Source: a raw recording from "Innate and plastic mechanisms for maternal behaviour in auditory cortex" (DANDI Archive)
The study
Pups away from the nest emit ultrasonic distress calls, and virgin females can learn to retrieve them while co-housed with a mother and litter. The authors imaged calcium in excitatory or inhibitory auditory cortex neurons of female mice during tones, recorded pup calls and tempo-morphed calls, asking how much of the sensitivity to calls is innate and how experience and oxytocin shape it.

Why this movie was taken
It is one of many recordings made to compare responses to calls with the most common inter-syllable interval (prototypical) and other calls. Mouse EV06 (C57BL/6) is a pup-experienced, co-housed virgin; left auditory cortex, in vivo. Two-photon imaging of a calcium indicator (type not recorded) in excitatory neurons; a cell brightens as calcium rises with firing. Both call types were played; sound times are not stored. The session label lists calls j1a (non-prototypical), j6a (prototypical) and j6b (class not stated). One grey panel, 232 frames over 59.14 s (about 3.9 per s), from raw frames 135-368 of 1220. Running mean of 3 frames (0.8 s), light smoothing, fixed contrast, gamma 0.7; no correction for motion or bleaching, so shifts in position or focus can change brightness. Scale not recorded. Not chosen for its content; may be uneventful.

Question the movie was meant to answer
Do excitatory neurons change in brightness while prototypical and non-prototypical pup calls are played, and if so which cells and when?

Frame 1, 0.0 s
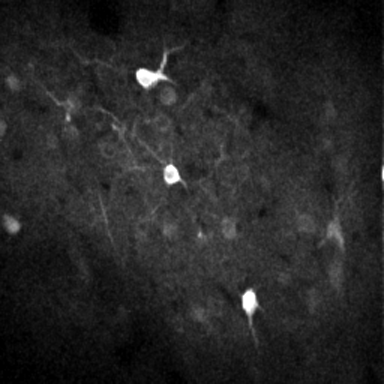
This is a living patch of left auditory cortex in a female that has lived with pups, where excitatory neurons carry a calcium indicator. These cells normally receive sound-driven input relayed through the thalamus, along with recurrent excitation and local inhibition. When they spike, voltage-gated channels admit calcium and the soma brightens, then fades as calcium is cleared; with a slow indicator delivered by virus, the signal in mouse cortex took about 1.8 s to halve [PMC4177405]. The experiment asks which cells fire to pup calls with the common syllable rhythm and which to other calls; in related work, experience and oxytocin shape auditory cortex for pup distress calls [PMC8387235].

One frame cannot separate firing from resting brightness, so this is only a baseline. Most visible neurons are dim, several of them faint rings around a darker nucleus, as expected for an indicator kept out of the nucleus and cells with low calcium. Three somata are far brighter, and parts of all three are saturated, which hides further rises. The upper and central ones have long, thin branches lit as well, which suits calcium still high from spikes that invaded their dendrites shortly before the clip; strong expression or high resting calcium remains possible. A cell cut off by the right edge is bright too, and a dimmer neuron on the left shows a lit process. A diffuse neuropil glow, the pooled signal of many thin processes, fills the space between cells, and the dark gaps are probably blood vessels. Whether a call is playing now is unknown.

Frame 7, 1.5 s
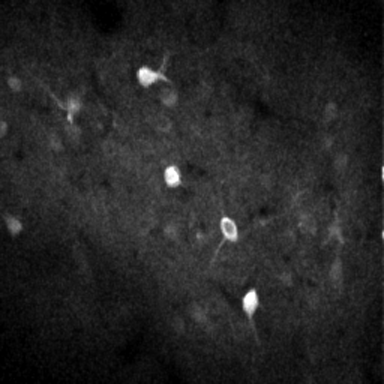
One excitatory neuron, between the central bright soma and the lowest one, has most likely fired a burst of spikes. It sat dim until about 1.0 s, then brightened within half a second into a sharp ring around a dark nucleus, with a process now visible at each end. That fits calcium entering through voltage-gated channels as spikes invade soma and proximal dendrites, while an indicator kept out of the nucleus lights only the cytoplasm. The 0.8 s averaging probably stretches a more abrupt onset. The tissue barely moves sideways over these 1.5 s, which favours firing over refocusing.

It is not quite alone. The neuron at the left with the lit process brightens by about 40% up to 1.0 s, its dendrite peaking slightly earlier, and a second cell cut off by the right edge begins to rise at 1.3 s. Most other dim somata stay level, so activity is sparse rather than population-wide. Whether a call drove it cannot be said.

Fine dendrites near the central soma fade over the same interval while the soma stays near saturation. This is probably calcium leaving thin branches, with more membrane per volume, before it leaves the soma, although a small depth change cannot be excluded.

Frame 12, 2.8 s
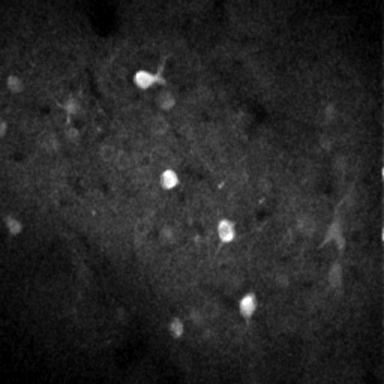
The cortex moves here, but the ringed neuron's rise is still best read as firing, and another neuron probably fires too. Its calcium signal peaks by 2.0 s, before the tissue jumps. Between 2.0 and 2.3 s every bright soma shifts the same way by roughly a tenth of a cell width, with another small shift by 2.8 s, and the central and ringed cells briefly look doubled because the averaging mixes two positions. All the bright somata dip together at this moment, so that dip is motion, not calcium. The animal probably moved, displacing the brain.

A soma to the lower left of the lowest bright cell climbs from near background from about 2.0 s and is more than twice as bright by 2.8 s. No other soma appears from nothing with it, and inactive somata keep their brightness, so firing is the likelier cause, though it overlaps the shift and refocusing may add to it.

The ringed neuron stays bright as its long processes fade, as expected if thin dendrites clear calcium before the soma. The triangular neuron near the right edge shows more of its soma and branches, which the shift alone could explain. Whether the movement, a call or spontaneous activity preceded the firing is unknown.

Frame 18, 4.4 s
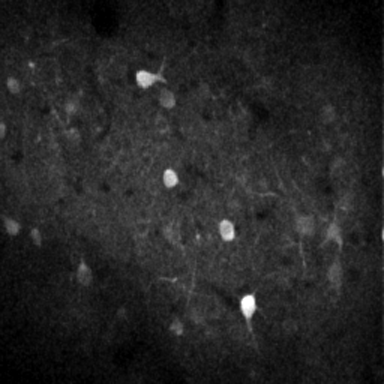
Several excitatory neurons probably fire one after another here, while the tissue moves much less than before. The lowest bright neuron's signal recovers and climbs back to saturation around 3.3 s with its long dendrite, and it stays there while the top and central cells keep fading, so fresh spiking probably adds to the return from the shift. At about 3.6 s branches light up above and below the dim soma left of the triangular neuron, and that soma brightens too. This looks like spikes spreading through its own tree, although continuity is not proven. A small soma near the left edge becomes bright by 3.8 s, and from 4.1 s a pyramidal-looking soma rises in the dark lower-left region.

The soma lower left of the lowest bright cell peaks near 3.1 s and then fades smoothly, like calcium being cleared. The ringed neuron, the top cell and the central cell also dim gradually, and somata with no activity keep their brightness, which argues against a general change of focus or bleaching. Different onset times in different cells fit sparse firing better than one plane sliding past them all. Slight refocusing after the earlier jump may still contribute. No call response can be identified here.

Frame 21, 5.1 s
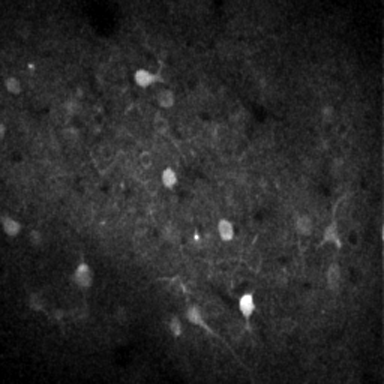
A neuron just left of the lowest bright cell probably fires here, as part of a wider surge of activity. At 4.4 s only a diffuse glow marks its position; by 5.1 s its soma is bright and a long process is lit below the lowest cell. A segment above it brightens over the same half second, so this may be one of its own dendrites. Soma and processes rising together suit spikes that invade the arbour and open calcium channels along it.

Other cells join within the same second. The pyramidal-looking soma in the dark region more than doubles, the small spot left of the ringed neuron climbs steadily, perhaps a process cut end-on or the edge of an active cell, and a small soma with short processes begins to glow deeper in the dark region. The diffuse neuropil also brightens across the whole field and peaks near 5.1 s, strongest relative to its resting level in the dark lower-left region, as if many unresolved axons and dendrites were active together. Inactive somata stay level and the tissue moves only slightly, so drift explains little of this.

The top, central and ringed cells continue to fade as calcium is cleared. Shared input, perhaps a call, could have driven the surge, but sound times are missing.

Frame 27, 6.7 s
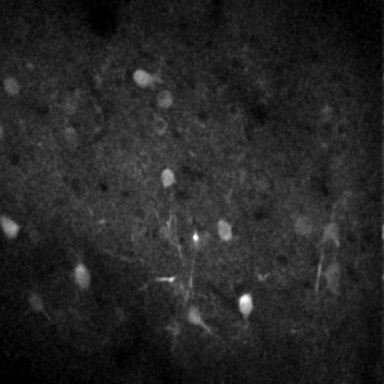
The soma at the left edge probably fires here: it brightens by more than half between about 5.1 and 5.9 s, then begins to fade. The small spot left of the ringed neuron keeps climbing to a peak near 6.1 s, and the pyramidal-looking soma in the dark region makes a second, smaller rise at about 6.1-6.4 s. The neuron left of the lowest cell peaks near 5.4 s and declines. The surge in the neuropil also subsides by about 6 s, so many fine processes are probably recovering together.

Thin branches come and go within a second or two. A process below the central soma brightens at about 5.6 s, and stretches farther from that soma peak nearer 6.7 s. The delay is far too long for one back-propagating spike, so these stretches probably belong to different cells active at different moments; slow refocusing could also contribute. A straight process beside the triangular neuron brightens at about 6.7 s. Two thin processes converge above the neuron left of the lowest bright cell, one in line with the small spot, though continuity is not shown.

The lowest, central and top cells dim steadily, their dendrites first, as expected for calcium clearance after bursts. No call response is identifiable.

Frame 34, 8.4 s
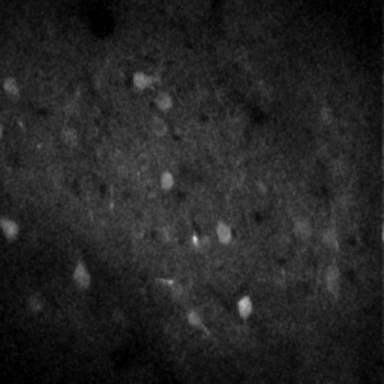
The active neurons are clearing calcium, and no soma shows a new rise that can be read as firing. The top, central, ringed and lowest cells, the left-edge soma, the pyramidal-looking soma and the small spot all dim smoothly over the same seconds, while somata that never brightened hold steady. That combination fits pumps and exchangers removing calcium after earlier bursts better than a change of focus or bleaching, which would dim the inactive cells too.

Thin dendrites disappear first: the two processes converging above the neuron left of the lowest bright cell fade by about 7.9 s, and the straight process beside the triangular neuron by 8.2-8.4 s. With more membrane per volume, thin processes can lose calcium faster than somata, so this order is expected during recovery.

The tissue does move a little, all cells shifting together around 8.2 s, and this may hide or reveal the shortest segments, including the few that appear on the left. The small bright spot outlasts its apparent connecting process and stretches into a short streak, partly through motion blur. Its slow fade matches that of the somata. No call response is identifiable.

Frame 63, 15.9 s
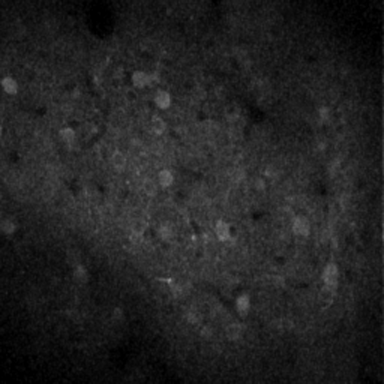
One excitatory neuron, to the upper left of the central soma, probably fired a brief burst near 9.5 s. It is barely detectable at 8.4 s, becomes a sharp ring around a dark nucleus at 9.7 s, and is almost gone by 11.0 s. The central soma and other neighbours barely change in position or shape, and a faint ring remains there at 15.9 s, so calcium entering with spikes and then being cleared fits better than a shift in focus.

The dim soma left of the triangular neuron probably fires at about the same time. Branches around it light up together at 9.7-10.2 s in nearly the pattern seen near 3.6 s, and the soma itself brightens by about a quarter, so they may be its own dendrites. Elsewhere separate dendrites light up briefly: a V-shaped process at the edge of the dark region from about 10.5 s, an upright segment left of the central soma near 12 s, and short segments near 13.3 and 14.6 s. Their parent somata are not visible, so they may belong to cells above or below the plane.

The left-edge soma, the pyramidal-looking soma and the lowest bright cell fade over several seconds. Inactive somata do not fade with them, so calcium clearance explains this better than drift or bleaching. Without sound times, none of this activity can be assigned to a call.

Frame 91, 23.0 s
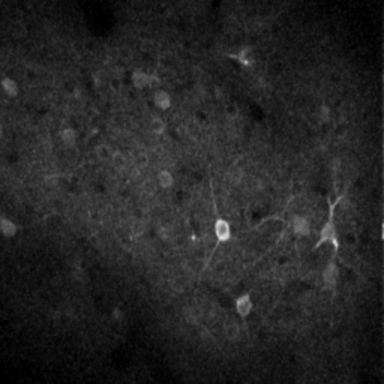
Several excitatory neurons fire within about a second of each other, giving the clearest case so far for joint activity. The triangular neuron near the right edge and a small neuron at the top rise first, near 22.5 s, with branches. The ringed neuron stays dim through about 22.3 s, then by 23.0 s is again a bright ring around a darker nucleus, with processes visible at opposite ends. The left-edge soma and the lowest bright cell are rising by 23.0 s. Inactive somata hold their brightness and the tissue barely shifts, so calcium entry with spiking fits much better than drift. Most other somata stay dim, so the activity is still sparse.

The dim soma left of the triangular neuron probably fired earlier, near 20.5 s. Branches above and below it light up together by 20.7 s and last through 21.8 s, in the pattern seen near 10 s, while the soma brightens by more than a third. The same tree lighting again in the same place argues for a repeated burst in one cell rather than a chance change of focus.

The V-shaped process at the edge of the dark region also lights up again, near 19-20 s. A small tissue shift blurred the field at 19.5 s, so movement-related input remains possible, as does a call.

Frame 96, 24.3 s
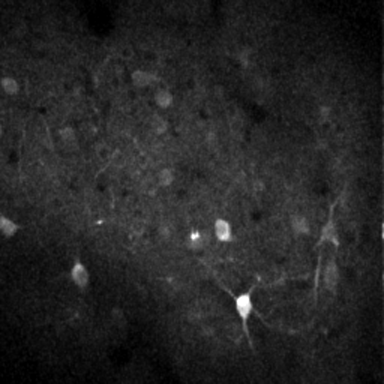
The neuron below the ringed cell fires a strong burst here, joining the group that began just before. Its soma climbs from a dim ring at 23.0 s to near saturation by about 23.8 s, and upper, lower and lower-right dendrites light up around it over the same interval. Spikes invading the arbour would open calcium channels along all these branches within milliseconds; averaging over 0.8 s and a burst of several spikes would make the climb look gradual.

Two further sites rise slightly later. The pyramidal-looking soma in the dark region goes from nearly invisible to bright between about 23.6 and 24.3 s, and the small spot left of the ringed neuron brightens and swells over a diffuse glow, perhaps an active soma or thick dendrite just outside the plane. The left-edge soma also reaches its peak near 23.8 s. The ringed neuron peaks at 23.6 s and starts to fade, losing both processes before its soma, as do the small top neuron and the triangular cell's branches, so recovery is already under way in the cells that fired first.

Inactive somata stay level throughout, which argues against the plane sliding. The staggered onsets, spread over little more than a second, suggest shared or recurrent input, but no call response can be isolated.

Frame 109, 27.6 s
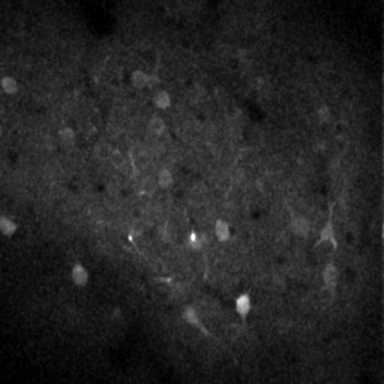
Most of the neurons that fired together are now clearing calcium. The neuron below the ringed cell loses its dendrites from the far ends inward, keeping only a short stub by 26.1 s, while its soma dims from near saturation. Thin dendrites, with more membrane per volume, can clear calcium faster than somata, so this is the expected order of recovery. The ringed cell dims too, while inactive somata keep their brightness, so neither drift nor bleaching is needed.

Two cells fire again or anew. The triangular neuron brightens a second time at about 25.6 s, its soma and branches together, before its first signal has fully faded. At 27.6 s the tapered neuron left of the dimming cell rises with its process, as it did near 5.1 s, though more weakly and less sharply.

Local dendritic signals continue. The curved V-shaped process at the edge of the dark region lights up near 25.3-25.9 s, and an upright segment left of the central soma follows, both at places that lit up near 11-12 s. Repeats at a fixed place suggest recurring activity in the same branches. The small spot holds its peak until about 26 s and then fades slowly; its surrounding glow resolves no soma. No call response is identifiable.

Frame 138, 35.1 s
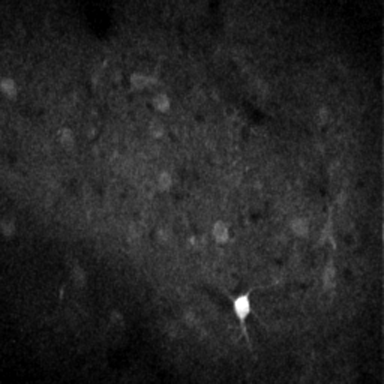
The lowest bright neuron fires another strong burst. Its soma dims until about 31.7 s, then rises to half-height by 32.5 s and is saturated by 33.3 s, with upper, lower and lower-right dendrites lighting up together in the pattern of its burst at 23-24 s. It stays near saturation to 35.1 s, which hides the true peak and suggests prolonged or repeated spiking. The nearby ringed neuron and the inactive somata change little, so refocusing is a poor explanation.

The dim soma left of the triangular neuron joins it near 32.5 s: the same branches light up as near 10 and 21 s, and the soma brightens. Branches also appear above the tapered neuron. These cells may share input.

The pyramidal-looking soma, the left-edge soma, the tapered neuron and the small spot fade smoothly over the same seconds. They are still clearing calcium from bursts at 23-28 s, so their dimming while the lowest cell brightens does not require a change of plane.

Around 28.7-28.9 s scattered points and short segments light up across the upper right, with the V-shaped process peaking at 29-29.5 s, and are mostly gone by 30.2 s. Their parent somata are not visible; they may be branches of an active cell outside the plane. No call response can be assigned.

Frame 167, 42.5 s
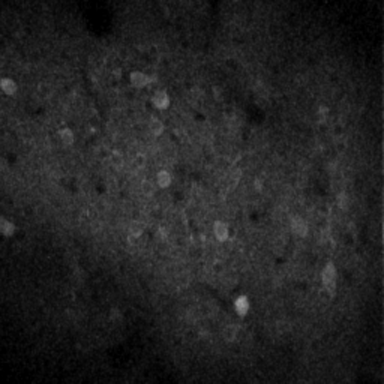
The lowest bright neuron is clearing calcium after a period of firing. Its soma stays saturated through about 36.4 s, hiding when the decline began, then dims steadily to 42.5 s. The central and ringed somata stay nearly constant, which argues against bleaching or a general loss of signal. The decline takes several seconds, so the indicator is probably slow, or spiking tapers off. Its dendrites shorten toward the soma and are almost gone by 38.9 s, before much of the somatic dimming, as expected if thin processes clear calcium first.

The left-edge soma fires again in the meantime: it is at its dimmest near 38.2 s, doubles by 39.4 s and then fades.

A compact spot at the edge of the dark region, well left of the ringed neuron, appears at 37.6 s, peaks at 38.4 s and is gone by about 41 s. An upright segment above it lights up at the same time, and both places lit up together around 28 s. This suggests a local dendritic calcium event, or firing in a cell whose soma lies outside the plane. Thin parallel processes also brighten briefly beside the elongated right-hand soma, which itself stays level. Small tissue shifts near 38 s may affect the thinnest segments. No call response can be assigned.

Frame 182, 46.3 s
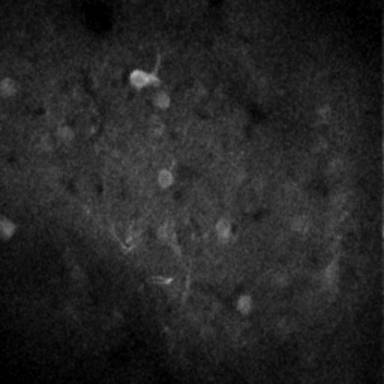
At least three excitatory neurons fire here. The soma above and slightly left of the lowest bright cell brightens into a ring by 43.0 s and fades from about 43.5 s. The left-edge soma nearly doubles over the same second, peaking at 43.8 s. A neuron near the top, still dim at 43.0 s, becomes a bright ring with long dendrites by 43.8 s and peaks near 44.3-44.5 s. All were already in view and inactive neighbours hold position and brightness, so calcium entry with spiking fits better than refocusing. The top neuron's thin left-hand dendrite fades by 45.1 s, well before its soma, as expected if thin processes clear calcium faster.

A small ring-shaped soma to the lower right of the lowest cell also brightens weakly from about 44.3 s. Branches light up near the elongated right-hand soma at 43.8 s, then others left of centre and along the dark region from 44.5 to 45.6 s. With somata steady, these are probably dendritic calcium events, some at places that lit up earlier. By 46.3 s the tissue has shifted, so the top neuron's filled-in nucleus and the changed dendrites cannot be read as calcium alone. Whether a call drove any of this is unknown.

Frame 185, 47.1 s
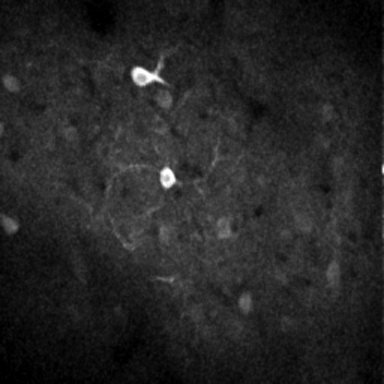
Two excitatory neurons probably fire together here: the top neuron for a second time, and the soma near the middle of the field, probably the earlier central one. The middle soma goes from a dim ring at 46.3 s to near saturation by 47.1 s, while the top neuron brightens in step and its nucleus darkens relative to the cytoplasm. Other somata nearby stay level or dim slightly, so calcium entry with spiking fits better than refocusing alone. The smooth climb may be an abrupt onset stretched by the averaging.

Thin processes around the middle soma brighten with it, including an arc to its left and a branch to its right. Patches appear in several places by 46.6 s rather than creeping outward, as expected if spikes invade its arbour rapidly, though their continuity with the soma is not proven.

A small depth shift still contributes: the process below the ringed neuron's neighbour vanishes and the elongated right-hand soma sharpens. A cell cut off by the right edge also brightens, ambiguously. Shared input, perhaps a call, could link them, but sound times are missing.

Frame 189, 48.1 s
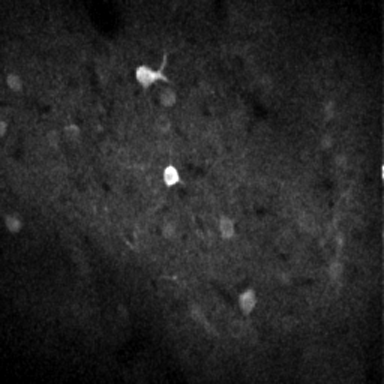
The middle excitatory neuron is probably starting to recover from its burst, with calcium falling first in its thin dendrites while the soma stays high. The outer part of the left arc fades by 47.4-47.6 s, the right-hand branch shrinks to a short stretch, and nearly all these processes are gone by 48.1 s. The soma remains near saturation, peaking around 47.6 s, so its own decline may be partly hidden. The process below it visibly meets the soma at 47.4-47.6 s, which strengthens the case that this dendrite, at least, belongs to that cell.

A small depth shift also contributes. That lower process sharpens while the others fade, and the top neuron gains a bulge beneath its soma as its nucleus fills in and its upper branch shortens. Its dimming therefore probably mixes calcium clearance with refocusing. The soma near the bottom brightens and enlarges as a faint process appears beside it, so firing cannot be separated from drift there. No call response can be assigned.

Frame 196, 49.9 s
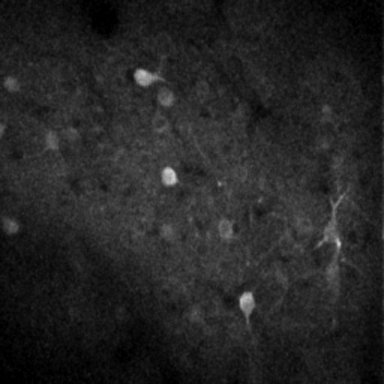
The triangular neuron near the right edge very probably fires at the end of this interval. It is only a blurred streak through 49.4 s, then its soma and branches on both sides emerge together by 49.7 s and sharpen by 49.9 s. The tree that lights up is largely the one that lit near 22.8 s, as expected if spikes invade the same arbour again. Its brightest part is the base of a lower branch, which may reflect strong calcium entry there or simply how the cell is cut by the plane. Cells shift slightly together at this moment, so refocusing may sharpen it but is unlikely to light a whole tree.

The middle neuron is clearing calcium after its burst: its soma falls steadily from near saturation between 48.4 and 49.9 s, on course to halve in under three seconds. Its remaining process disappears first. The top neuron fades in parallel and loses its upper branch.

The lowest bright neuron brightens by about half near 48.1-48.4 s, probably a small burst, though the tissue was shifted then; it gains a descending dendrite by 49.9 s. Of two adjacent somata on the left, one slowly fades as the other strengthens; with the tissue displaced, a change of plane could explain that pair. No call response can be assigned.

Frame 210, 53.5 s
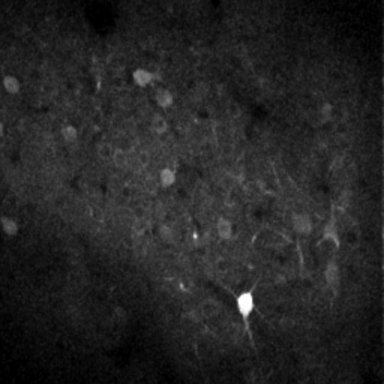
The lowest bright neuron very probably fires a strong burst here, at the end of a run of sparse firing in several cells. A smaller rise near 50.2 s comes first; its soma is somewhat dim at 51.7 s, brightens by 52.2 s and is saturated by 53.0 s, so its peak is hidden. Two upper dendrites and a thin lower-right one light up around the soma together and the descending one brightens, as expected if back-propagating spikes open calcium channels throughout the proximal arbour. The ringed soma to its upper left stays steady, so refocusing alone is a poor explanation.

Other cells fire briefly in turn. A small soma above and right of the top neuron appears by 50.4 s as a ring with one long process and fades by 53.0 s. The triangular neuron peaks at about the same time and then declines, its branches first. The left-edge soma rises near 50.2 s, another soma on the left flashes at 51.5-52.0 s, and the small spot left of the ringed neuron brightens with the lowest cell's burst at 52.2 s.

The middle neuron keeps dimming, consistent with calcium clearance. At 53.5 s branches light up around the dim soma left of the triangular neuron, in the pattern seen near 10, 21 and 33 s, which suggests the same tree is active again. Whether a call triggered any of this is unknown.

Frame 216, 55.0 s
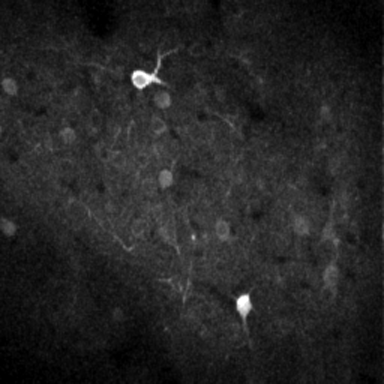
The top excitatory neuron very probably fires another burst, about two seconds after the lowest one. Its soma stays dim through 54.3 s, starts brightening at 54.5 s and is a bright ring around a darker nucleus by 55.0 s. Its forked upper branch and short right-hand process light up with it, as expected if spikes invade the proximal arbour and open calcium channels. The soma just below it stays level, so the blurring and small tissue shift around 54.0 s cannot explain a rise this large.

Thin processes also appear from 54.8 s along the dark region, left of the lowest neuron and near the top cell. Processes along the dark region also lit up around this neuron's burst near 44.5 s, so shared input is possible, but refocusing after the shift could contribute.

The lowest neuron is probably starting to clear calcium: its thin upper and lower-right dendrites fade first, while its soma dims only slightly from saturation. A call could have driven either burst, but the sound times are missing.

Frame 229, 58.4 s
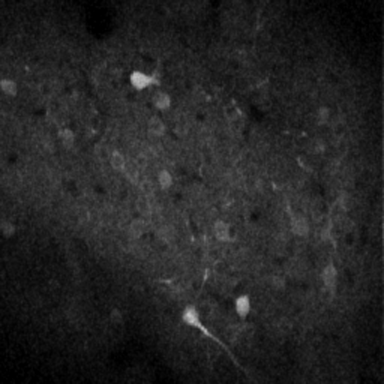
The excitatory neuron left of the lowest bright cell fires here, as it did near 5.1 and 27.6 s. Its soma is nearly indistinguishable from background at 57.3 s, faint by 57.9 s and bright by 58.4 s, when the long process running below its neighbour lights up with it. A segment above, pointing toward the soma, brightens in step and is probably one of its dendrites. The lowest cell and the ringed soma keep their outlines and positions, so calcium entry with spiking fits better than drift.

Scattered points and short segments across the upper right light up from 57.9 s, peaking near 58.1 s, in a pattern resembling the one near 28.7 s, again about when this neuron is active. They may be branches of a cell outside the plane that shares its input. The faint ring to the upper left of the middle soma, which flashed near 9.7 s, brightens weakly by 58.4 s. A tiny bright point near the upper left edge also flashes at about 56.5 s.

The top and lowest neurons are clearing calcium after their bursts: both somata dim steadily as their dendrites shorten. The top cell's nucleus also fills in, suggesting a small plane change. Processes along the dark region mostly fade by 57.3 s. No call response can be assigned.

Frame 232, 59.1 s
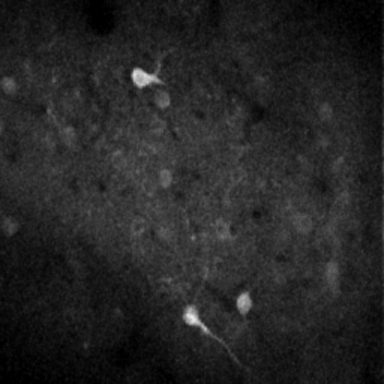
The neuron left of the lowest bright cell still holds calcium from its burst, peaking near 58.9 s. Its soma and long lower process stay bright to 59.1 s, while the segment above it fades after 58.6 s, as expected if a thin dendrite clears calcium faster; slight refocusing could add to this.

The top neuron may be starting to fire again. It dims until 58.9 s, then in the last frame its soma brightens by about a sixth, its nucleus looks darker and its upper branch and right-hand process lengthen. Other somata do not brighten with it, which favours spiking. The soma also moves slightly along with the lowest cell, however, and a single frame at the end of the clip cannot separate a new burst from a change of plane.

On the left, a thin process leading to a dim soma appears by about 58.4 s, is clearest at 58.9 s and then weakens. The soma itself does not brighten, so this is either a local dendritic calcium event or a branch crossing the plane. The faint ring nearby and several short right-hand segments also fade. The recording ends with no activity assignable to either call type.

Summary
Excitatory neurons in auditory cortex admit calcium when they spike, then clear it over seconds, so the indicator records sparse bursts. Here single somata rise within about a second and take roughly 0.5-5 s to fall by half, their thin dendrites fading first. Several inactive somata stay level throughout, so most of these changes are firing rather than focus or bleaching. The top and middle neurons were probably still clearing calcium from recent bursts at 0.0 s.

Activity comes in loose clusters. The ringed neuron fires at 1.3 s, then the pyramidal-looking, tapered and left-edge cells fire at 4-6 s while the whole neuropil brightens. At 22.5-24 s the triangular, ringed, left-edge, lowest and pyramidal-looking cells rise one after another. The lowest neuron fires again at 32.5 and 52.2 s, the top neuron at 44.0, 46.9 and 54.8 s, the middle one at 46.9 s and the tapered one at 58.4 s. Between clusters most somata are dim. Tissue shifts are real at 2-3 s and 46-50 s, and blur thin processes there.

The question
Partly. A minority of excitatory neurons clearly brighten, at the times above; about twenty do so at least once, several of them repeatedly with the same dendritic tree. In two other recordings of this field, one with much less tissue movement, the same neurons show similar fast rises and slow decays, which supports reading them as firing.

Whether prototypical or non-prototypical calls drove any of this is not answered at all. Sound times are missing, no cell can be compared across call types, and spontaneous or movement-related firing is equally possible. Saturation prevents reliable ranking of the largest responses.

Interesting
1. Different neurons fire within about a second of each other, most clearly at 22.5-24 s, and the neuropil glow rises across the field near 5.1 s and slightly near 23 s. They may share input, perhaps a call, or excite each other. The pairing is loose: the top neuron fires with the middle one at 46.9 s but without it at 44.0 and 54.8 s. Moderate confidence for the clustering, low for the cause. Test with sound times and correlations over the full recording.

2. The same dendritic tree around the dim soma left of the triangular neuron lights up near 10, 21, 33 and 53 s, each of the first three times with a modest somatic rise. Other segments, such as the upright one left of the middle soma near 12, 26, 28, 38 and 45 s, repeat with no visible soma. The first is probably back-propagating spikes; the second could be local dendritic calcium or cells outside the plane. Moderate and low confidence. Test with fast volumetric imaging of sparsely labelled neurons.

3. Tissue shifts precede some activity, but across thirty onsets they are no larger beforehand than at other times in the clip. In other studies movement usually lowers auditory cortex firing [PMC6751373]. Movement is therefore not shown to trigger these bursts. Test with synchronised face, pupil and running recordings, and silent trials.

